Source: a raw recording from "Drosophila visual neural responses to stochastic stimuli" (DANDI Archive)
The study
The authors alter ion channel expression in single cell types of the fly motion-detection circuit and ask how the timing of excitatory and inhibitory inputs relates to the speed tuning of the direction-selective T4 (light edges) and T5 (dark edges) cells. Mi1 is a medulla neuron that excites T4.

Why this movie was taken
It is one of many recordings of Mi1 responses to visual stimuli, in control flies and flies with a manipulated channel. This living female Drosophila carries a dominant-negative eag potassium channel in Mi1 (Mi1_GC6f_eagDN). A single panel shows two-photon fluorescence (930 nm excitation) of GCaMP6f in Mi1 in the optic lobe, brighter when calcium rises. The clip is an excerpt, raw frames 8217-8996 of 10105, with 4 averaged per frame: 195 frames over 0-59.69 s, about 0.31 s apart, so faster changes are blurred. Times assume 13 Hz; the series header says 3 Hz, taken to be an error. Frames appear already motion-corrected, which can leave black margins and jumps; there is 1 px smoothing, fixed contrast and no bleaching correction. Horizontal stripes or uniform flicker are probably stray stimulus light. Stimulus content and timing are not stored, the scale is not recorded, and the view may be rotated or mirrored.

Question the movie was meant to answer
Does Mi1 calcium fluorescence change over time during a visual stimulus session in this genotype, and if so where and how quickly?

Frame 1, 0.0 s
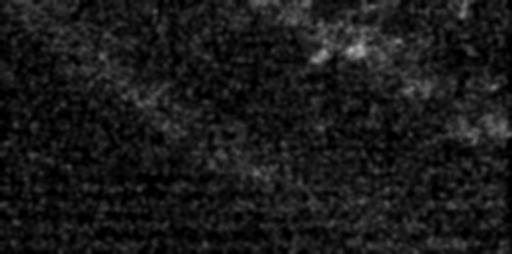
Mi1 neurons repeat once per visual column across the medulla, each sending a thin process through its depth and branching in distinct layers, chiefly M1, M5 and M9/10. Known circuit work gives the logic: L1 releases less inhibitory glutamate when light increases, so Mi1 depolarizes, calcium enters, and its M10 terminals release acetylcholine onto T4 dendrites. Eag is a voltage-gated potassium channel that helps repolarize membranes. Blocking it in Mi1 might enlarge or prolong depolarization and shift the timing of T4's excitatory input, though a single fly without a control cannot test that. GCaMP6f reports calcium, an indirect and slower readout of voltage.

At this moment most of the Mi1 arbors have low fluorescence. Two roughly parallel, oblique bands stand out weakly from the dark neuropil between them, probably two of the layers where Mi1 branches, although the frame does not identify which. One band is faint and diffuse. The other is patchy, with two neighbouring spots clearly brighter than the rest, plausibly the arbors of individual columns. Those spots could be raised calcium in columns viewing a light increment, or simply more indicator or better focus; only changes over time can separate these.

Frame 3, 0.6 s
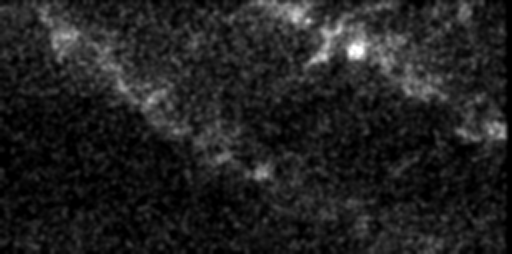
Mi1 calcium has probably risen in both layers within about 0.6 s. The fluorescence of each layer roughly doubles, the fainter one gaining most, while the unlabelled tissue beyond them does not brighten, so stray stimulus light, which would lift the whole field, is a poor explanation. The faint band gains discrete patches along its length. In the other band, one of the two spots noted earlier becomes the brightest site, and its neighbour resolves into a thin, branched neurite.

A rise in two layers together is what you would expect if the display depolarized many Mi1 cells: these neurons are small, and graded voltage spreads from the outer to the inner arbors, opening calcium channels in both. Faint horizontal stripes, probably stray stimulus light, are present at 0.0 s and nearly gone by 0.3 s, so the display may have changed just as the rise began; what it showed is a guess. The arbors also sharpen as they brighten, so tissue movement or a focus shift could account for part of the gain, especially in the compact spot. A later decline with the arbors still sharp would strengthen the calcium reading.

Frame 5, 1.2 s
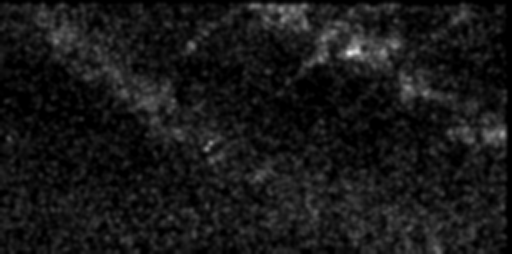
Mi1 fluorescence falls back sharply, but only for a moment, and the fading does not clearly mean calcium is being cleared. Both layers of arbors dim: the brightest spot shrinks and weakens a little by 0.9 s, then by 1.2 s the fainter band loses more than half of its signal and turns diffuse. If light-driven depolarization had paused, calcium channels would close, pumps and buffers would lower free calcium, and GCaMP6f would dim on roughly this timescale.

However, the arbors also shift sideways by a small amount at 1.2 s and change shape. The branched neurite loses definition as its thin extension into the gap between the layers becomes traceable, and a second fine process in that gap keeps much of its brightness while the arbors fade. The course of these processes across the layers fits the columnar Mi1 fibres that link outer and inner arbors. Unequal fading together with a sideways shift points to tissue movement, so this brief fall mixes movement with any real decline and cannot show whether blocking Eag prolongs Mi1 responses.

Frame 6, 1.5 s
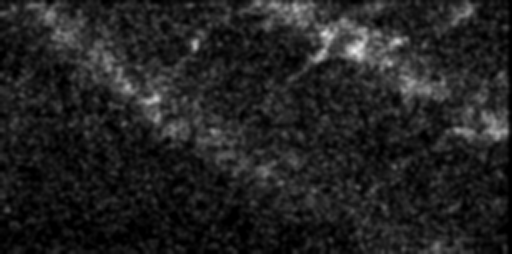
Mi1 arbors brighten again within one 0.3 s step, in both layers and across several neighbouring columns, so the preceding fall lasted no more than a moment. The branched neurite and the bright spot beside it regain intensity, and the fainter layer breaks up into patches, while the neuropil beyond it stays dark. GCaMP6f can rise this fast, so a shared depolarization, such as a light increment covering many columns, could open calcium channels in both layers together.

Movement is still mixed in, because the tissue also returns from its sideways shift. The fine process in the gap brightens mainly at one small spot, probably a swelling along it, while its shaft toward the patchy layer gains nothing, and arbors farther along the patchy layer change outline, one now appearing as a slender process. A calcium rise alone should not redraw an arbor, so tissue shifting through focus explains at least part of this. Renewed Mi1 activity is plausible, but one dip and recovery do not establish a rhythm or a link to the stimulus.

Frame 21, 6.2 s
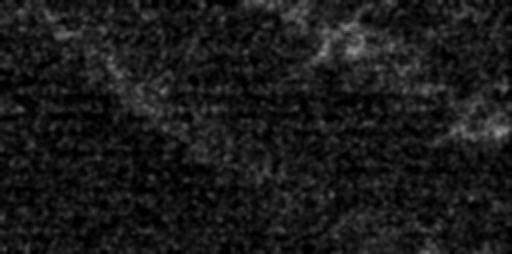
Mi1 calcium has probably fallen across both layers, the best candidate so far for a genuine decline. The arbors stay active through about 4.3 s, with the compact spot about equally bright near 2.5 and 4.3 s and weaker between. They then weaken in stages: both layers are lower at 4.6-5.5 s, yet the branched neurite, its neighbouring spot and the fine fibre in the gap are still well defined at 5.5 s. By 6.2 s both layers have about half of that signal, with the branched arbor still in place.

Faint horizontal stripes, probably stray stimulus light, appear at about 5.2-5.5 s, just before the steepest part of the fall. Added light cannot itself dim arbors, so the display may have changed as Mi1 activity dropped. The average background does not darken, which makes a simple light decrement a weak explanation; instead the background stops fluctuating from moment to moment, as it would if a changing pattern gave way to a steady screen. That remains a guess. Without changing contrast Mi1 would depolarize less and its calcium channels would close. Focus loss may deepen the final dimming, since the fibre is lost at 6.2 s. It nearly bridges the layers at 2.5 s.

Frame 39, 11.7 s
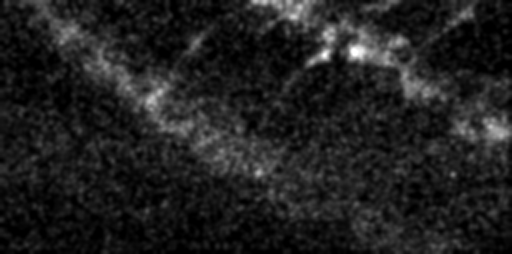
Mi1 calcium stays low for about four seconds and then probably rises in both layers together, the clearest recovery so far. The arbors are faintest near 8.0 s. At 9.5 s the compact spot and branched neurite brighten to almost twice their resting level for a single moment, while most of the fainter layer gains little, so this looks more like sharp local focus than activity of the whole layer. The real rise comes in steps: both layers brighten at 10.5 s, sag at 10.8-11.1 s, then brighten strongly along the same courses by 11.7 s, and the fibres crossing the gap brighten with them. That fits depolarization spreading through whole Mi1 cells in many columns better than focus alone, although the branched neurite changes outline.

The faint stripes persist through the low period to 10.2 s and are gone at 10.5 s, when the rise begins, so Mi1 probably followed a change in the display without a delay this sampling can resolve. The background light keeps about the same average but becomes more variable. A steady screen followed by a moving or flickering pattern would fit, since a cell that depolarizes to light increments would be driven repeatedly by changing contrast, but this remains a guess.

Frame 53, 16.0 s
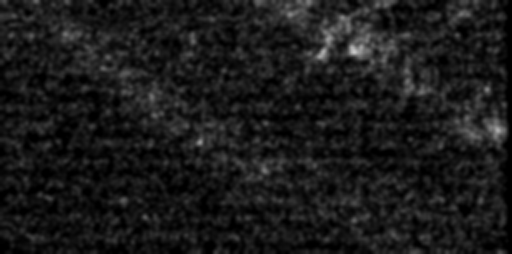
Mi1 calcium probably stays raised for about four seconds, then falls quickly in both layers. The arbors remain bright from 11.7 to 15.4 s, with the compact spot strongest around 12.9-13.2 s. By 16.0 s both layers have lost about half of their signal and the fine fibres between them are nearly lost. The branched arbor, the compact spot and the farthest arbors along their layer dim in place, which favours falling calcium over lost focus alone. Focus still varies: at 15.4 s the arbors beyond the compact spot blur while a more distant fibre sharpens.

Faint stripes begin by about 15.4 s, while the arbors are still bright, and are obvious at 15.7-16.0 s, as in the fall near 6.2 s, so a change in the display again probably ended the activity. Continuing contrast changes could sustain Mi1 calcium, with individual responses blurred by averaging. When that drive stops, calcium channels close and pumps clear the calcium. The drop, mostly within 0.6 s, shows no seconds-long tail, but without a control it cannot reveal how blocking Eag alters recovery.

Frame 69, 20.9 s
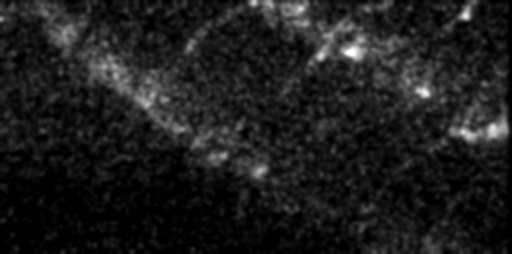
Mi1 calcium probably stays low for about four seconds, then rises in both layers between 20.0 and 20.9 s. During the quiet phase the arbors are weakest around 17.5-18.5 s and again at 19.7 s. The branched neurite fades, returns at 19.4 s and is lost again at 20.0 s, which suggests shifting focus. By 20.9 s the whole fainter layer has brightened to more than twice its level at 20.0 s along its course, along with the compact spot, the farthest arbors of the patchy layer and a curved fibre in the gap. Sharper outlines show that focus helps, but a rise this widespread again suggests depolarization of many columns.

The stripes last to 20.0 s, fade at 20.3 s as the rise begins and are gone by 20.6 s, repeating the earlier sequence. The last two rises begin about 10 s apart, as do the two falls, so alternating display periods probably drive Mi1, with a steady screen during rest and changing contrast during activity. The repeat argues against chance tissue drift as the main cause. It still cannot reveal Eag's contribution without a control.

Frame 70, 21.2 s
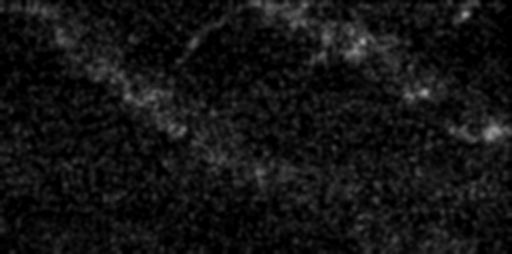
Mi1 arbors dim in both layers within one 0.3 s step, almost to their resting level, and falling calcium and a shift through focus both probably contribute. The fainter layer loses more than half of its signal, and the compact spot and branched neurite fall to the brightness they had in the quiet phases. The unlabelled background is also darker than usual at 20.9-21.2 s, so the display may have gone dark for a moment; a cell excited by light increments would hyperpolarize, close its calcium channels and dim, about as fast as Mi1 fell at the end of earlier active phases.

Focus adds to it. The compact spot breaks into a diffuse cluster, the branched neurite loses its straight processes, the next arbor along becomes two small spots, and the farthest arbors thin out. Meanwhile the curved fibre in the gap keeps about two thirds of its brightness, which a uniform loss of calcium would not produce. The stripes that marked the quiet phases are not back, so this is not the usual end of activity. The fall is too mixed to judge Eag's effect on Mi1 recovery.

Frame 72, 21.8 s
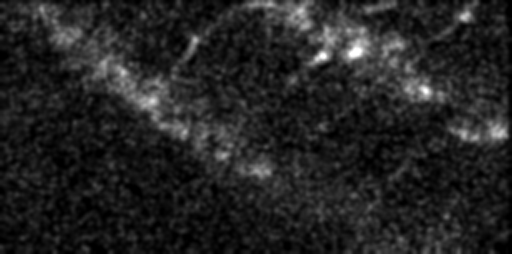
Mi1 calcium probably rises again in both layers, so the dip at 21.2 s was a brief interruption rather than the end of the active phase. By 21.5 s the compact spot, the branched neurite, the farthest arbors and much of the fainter layer have brightened, and by 21.8 s both layers are back near their level at 20.9 s. The curved fibre in the gap gains as well, although at 21.5 s it stands out less from a brighter background. The background light recovers at the same time, so a brighter display reopening Mi1's calcium channels across many columns could account for the shared gain.

Focus contributes too. By 21.8 s the curved fibre sharpens along its whole shaft, the branched neurite condenses into a bright swelling, and thin processes appear beside the most distant arbors and in the gap. These probably came into the focal plane, so the extra brightness of the compact sites is not all calcium.

The stripes remain absent, as in the earlier active phases. Continuing contrast changes could repeatedly drive Mi1, but movement makes the size of this single rebound unreliable for judging Eag's role.

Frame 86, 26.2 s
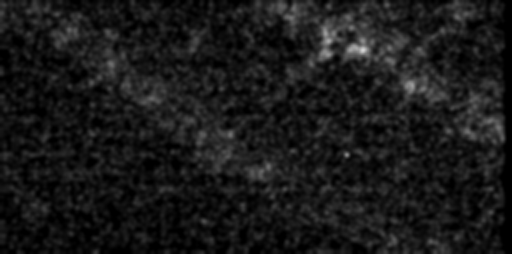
Mi1 calcium probably stays raised for about four more seconds, reaching the highest sustained level so far, then falls in both layers between 25.5 and 26.2 s. The arbors are strongest from 22.5 to 24.3 s, apart from a single-moment dip at 24.0 s that is fully recovered 0.3 s later, and somewhat lower and uneven from 24.6 to 25.5 s. The dip is unreliable: the branched neurite loses its long process while a short fibre appears elsewhere in the gap, so focus shifted. At the final fall, the compact spot and its neighbours dim in place and the other layer drops to about half, favouring a real calcium decline, although the fibres are lost too.

Faint stripes return between about 25.2 and 26.2 s. With falls near 6, 16 and 26 s, the 10 s repeat now strongly suggests that a cycling display drives Mi1, rather than drift or spontaneous activity. Calcium again drops mostly within about 0.6 s, so channel closure and clearance leave no obvious long tail. Any smaller delay from blocking Eag would need controls and unaveraged data.

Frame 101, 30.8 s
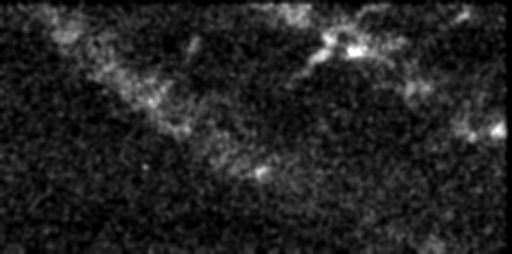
Mi1 calcium stays low for about four seconds, then probably rises in both layers between 30.2 and 30.8 s. The quiet phase gives the best control for focus so far: the branched neurite's oblique process is traceable but dim at 28.3 s and partly at 29.2 s, then follows nearly the same course at more than twice the brightness at 30.8 s. Better focus cannot easily explain that gain, whereas calcium entering depolarized cells can. The fainter layer brightens about 2.5-fold along its whole length, and the farthest arbors of the patchy layer brighten too, so many columns respond together. The compact spot's sharpening at 29.2 s, without a gain in the other layer, was probably local focus.

The stripes come and go through the quiet phase, are still weakly present at 30.2 s and are absent at 30.5 s, when the rise begins. This rise comes about 10 s after the last, strengthening the case for a cycling display. Onset takes no more than about 0.6 s, too coarsely sampled to show how blocking Eag affects Mi1 timing.

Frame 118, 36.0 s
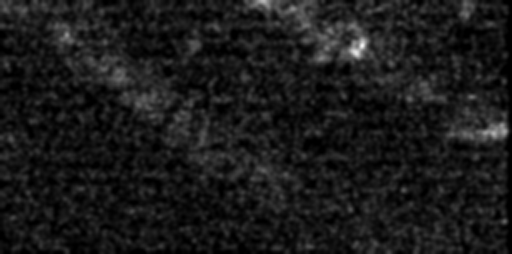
Mi1 calcium probably stays raised for about four more seconds, then falls in both layers between 35.4 and 36.3 s. Within the active phase, the compact spot and branched neurite peak at 32.3 s, weaken around 32.6-33.2 s and are strong again by 34.2-35.1 s. Fibres elsewhere in the gap sharpen at 32.6 s while the spot weakens, so focus shift explains at least part of that dip. At 35.1 s one fibre can be followed across the gap almost into the fainter layer, supporting its reading as a columnar Mi1 process linking two layers.

The stripes return at 35.4-35.7 s, when the arbors are still bright, and the fall follows, again about 10 s after the last. That order is what a display change that stops driving Mi1 would give. At 36.0 s the compact spot and the farthest arbors of the patchy layer remain visible above the rest. That could be calcium still clearing or simply more indicator there, so it is not evidence of slower recovery from blocking Eag. The lost neurite process also suggests some defocus.

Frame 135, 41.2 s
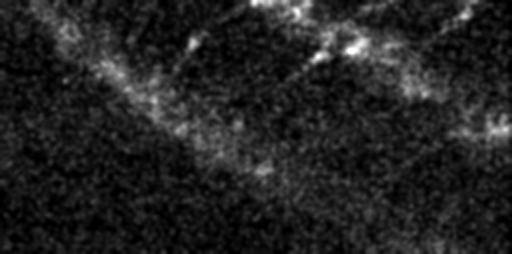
Mi1 calcium probably completes its fall, stays low for about four seconds and then rises in both layers between 40.3 and 41.2 s, again about 10 s after the last rise. The compact spot and the farthest arbors of the patchy layer, still raised at 36.0 s, reach their resting brightness by about 36.3-36.6 s. Their further fading to 38.8 s comes with blurred outlines and a small sideways shift and reverses at 39.1 s without any gain in the farthest arbors, so it is better explained by defocus than by slow calcium clearance, and is not evidence of an Eag effect.

The rise itself is better controlled. It starts at 40.6 s, dips at 40.9 s and is strong at 41.2 s. The fibre crossing the gap is dim but traceable at 40.3 s, and by 41.2 s it follows a similar course at about twice the brightness, with a swelling and shaft on either side. The fainter layer brightens along its whole length. The stripes fade out at 40.3-40.6 s, so the cycling display has probably depolarized many columns again, with sharper focus adding to the gain.

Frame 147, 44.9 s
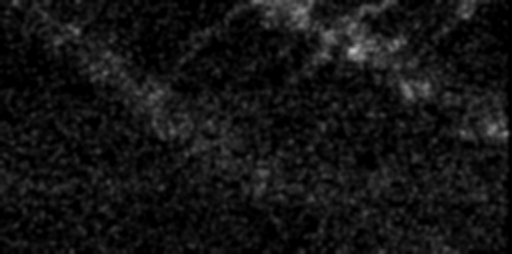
Mi1 calcium probably stays raised for most of this interval, then declines in both layers between 43.7 and 44.9 s. The compact spot peaks near 41.5-41.8 s, both layers are lower at 42.2-43.4 s, and much of the signal returns by 43.7 s. The fibre crossing the gap weakens in that dip and reappears with a longer shaft at 43.1 s, before the layers recover, so a focus shift explains at least part of it.

The later decline starts with an abrupt step at 44.0 s and is deepest at 44.9 s, when both layers are close to their resting level. The fibre's shaft is still traceable, though without its bright swelling, while the fainter layer fades along its length and the compact spot weakens. Less calcium entry, with continued clearance, would explain this, although tissue movement probably contributes.

The striped quiet phase is not back, and this dimming comes about 1 s before the 10 s cycle predicts. It may be a pause between contrast changes rather than the end of drive, so it says nothing about Eag's effect on recovery.

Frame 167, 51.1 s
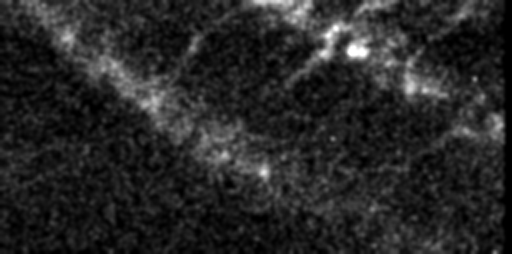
Mi1 calcium recovers briefly, falls to rest by about 46.5 s, stays low, then rises in both layers between 50.5 and 51.1 s, again about 10 s after the last rise. After the low point at 44.9 s both layers brighten again at 45.2-45.5 s, which supports reading that dimming as a pause during the active phase. The stripes build up from 45.5 to 46.2 s as the real fall takes place. The fall is uneven: at 45.8 s the fainter layer keeps distinct patches while the compact spot has weakened. Added stray light or focus could explain this, so it need not mean slower clearance in one layer.

The compact spot stays identifiable at rest and sharpens now and then, most at 48.3 s, without a comparable gain in the other layer, probably through focus. The stripes are gone at 50.5 s. Within the next 0.6 s the fainter layer brightens almost threefold along its length as the compact spot brightens strongly in place, fitting renewed calcium entry across many columns. The branched neurite and gap fibre, lost at 50.2 s, return sharply, so focus adds to the gain. Mi1 still responds strongly after repeated cycles, but Eag's contribution remains untested.

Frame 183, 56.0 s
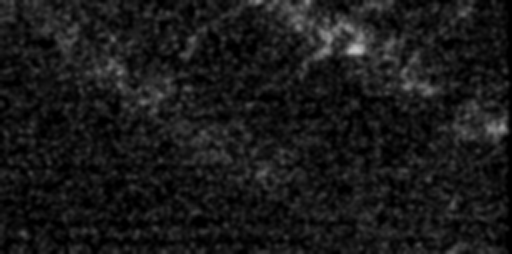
Mi1 calcium probably stays raised for more than four seconds, then falls in both layers almost entirely between 55.7 and 56.0 s, the sixth such fall and again about 10 s after the last. Both layers lose nearly half of their signal in that single 0.3 s step. This fall is comparatively well controlled for focus: the branched neurite, compact spot and upper part of the gap fibre keep recognizable outlines at 56.0 s but are much dimmer, and the fainter layer is reduced to weak patches. That fits closing calcium channels and clearance better than defocus alone. Faint stripes return at 55.4-55.7 s, before the fall, so the cycling display has probably stopped driving the cells.

Within the active phase, the gap fibre shrinks toward a spot around 52.6-53.5 s, even at 52.9 s when both layers and the compact spot are at their brightest, so tissue movement explains that loss. At 55.1 s the fibre runs right into a bright patch of the fainter layer, the strongest support yet that it is a columnar Mi1 process joining two layers. The branched neurite also passes through the patchy layer and continues beyond it, while no fibre leaves the far side of the fainter layer; the patchy layer is therefore probably the middle one, M5, and the fainter one probably M9/10. The signal still visible at 56.0 s could be unfinished clearance or resting indicator, so it does not show an Eag effect.

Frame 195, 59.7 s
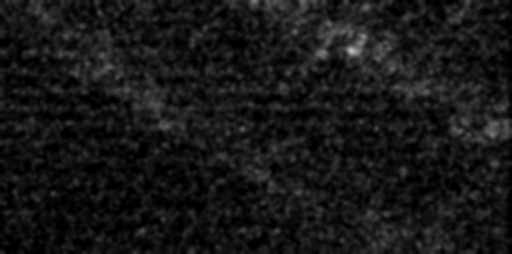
Mi1 calcium probably stays near its resting level until the clip ends, with no renewed rise in both layers. The stripes persist, though unevenly, as in earlier quiet phases. The compact spot remains the clearest site through 59.7 s, well after the fall, so the signal left there at 56.0 s was more likely resting fluorescence from plentiful indicator than unfinished clearance.

The small changes look like focus: at 56.6 s the branched neurite's process and the compact spot sharpen while the fainter layer weakens, and at 57.2 s that process is lost while the curved fibre reappears in the gap.

Over the movie, Mi1 shows six rises, counting the opening one, and six falls on a 10 s cycle, in both layers and many columns, with most transitions taking about a second or less. A cycling display probably drives this: stripes mark each quiet phase and vanish as each rise begins. Mi1 with dominant-negative Eag therefore still appears able to respond and recover repeatedly, but whether its timing is altered needs control flies and known stimulus times.

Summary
Mi1 neurons carry light-increment signals through the columns of the medulla to T4. In other work, Mi1 voltage follows luminance and Mi1 excites T4 with acetylcholine (PMC8891015), and driving L1 lowers Mi1 calcium in the inner layers (PMC6079023). Here GCaMP6f fluorescence alternates between low and raised states in two layers of arbors, probably M5 and M9/10, and in the fibres between them. Rises begin near 0.3, 10.5, 20.3, 30.5, 40.6 and 50.8 s, and falls come near 6, 16, 26, 36, 46 and 56 s. Each raised phase lasts about 5 s, the cycle is 10 s, and the raised level is about 2.2 times the resting one. Stripes fill the quiet phases and vanish as each rise begins. The background light keeps nearly the same average but fluctuates about three times more in the active phases, so a steady screen probably alternates with changing contrast. Focus shifts explain part of many smaller changes within phases.

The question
Partly answered. Mi1 fluorescence clearly changes over time, and calcium driven by the display is the best explanation for the repeated cycle. The change occurs in both layers, across many columns and in the fibres joining them: compare 0.0, 6.2 and 59.7 s (low) with 21.8 and 41.2 s (raised). Most transitions take about 0.3-1 s, as at 30.2-30.8 s and 55.7-56.0 s; the fall at 4.3-6.2 s is more gradual, and the one at 44-46.5 s is interrupted by a rebound. Sampling is too coarse for true onset or decay times. The best focus controls are 28.3-30.8 s and 55.1-56.0 s, when recognizable processes changed brightness. Stimulus timing is inferred from stray light. An effect of blocking Eag cannot be judged from this fly.

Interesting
First, both layers and their connecting fibres brighten together at the main rises. This could mean that graded depolarization spreads through whole Mi1 cells. I am fairly sure of the shared rise, but not that it is simultaneous within 0.3 s. Fast unaveraged imaging of single labelled cells, with a voltage indicator, could measure any delay between layers.

Second, calcium stays raised through each contrast phase, without loss of strength over six cycles. A second clip from this fly shows the same, about 2.2-fold, and two other flies with blocked Eag show 1.2- and 1.4-fold. One control clip shows the same 10 s cycle of stripes but no sustained rise, only faster fluctuations. Blocking Eag might let depolarization build up, but one control fly, imaged at a different time with unknown contrast, cannot show that. My confidence is low. Identical stimuli in many control and Eag-blocked flies, with a calcium-insensitive reference label, would test it.

Third, the arbors flicker within active phases, and their brightness tends to follow the background light by about 0.3 s. The correlation is weak (about 0.3) but beyond chance. Some dips, such as those at 21.2 and 44.0 s, follow a darker background. This fits Mi1 responding to single light increments and decrements, though movement contributes. My confidence is moderate. Recorded stimulus traces and unaveraged frames would settle it.

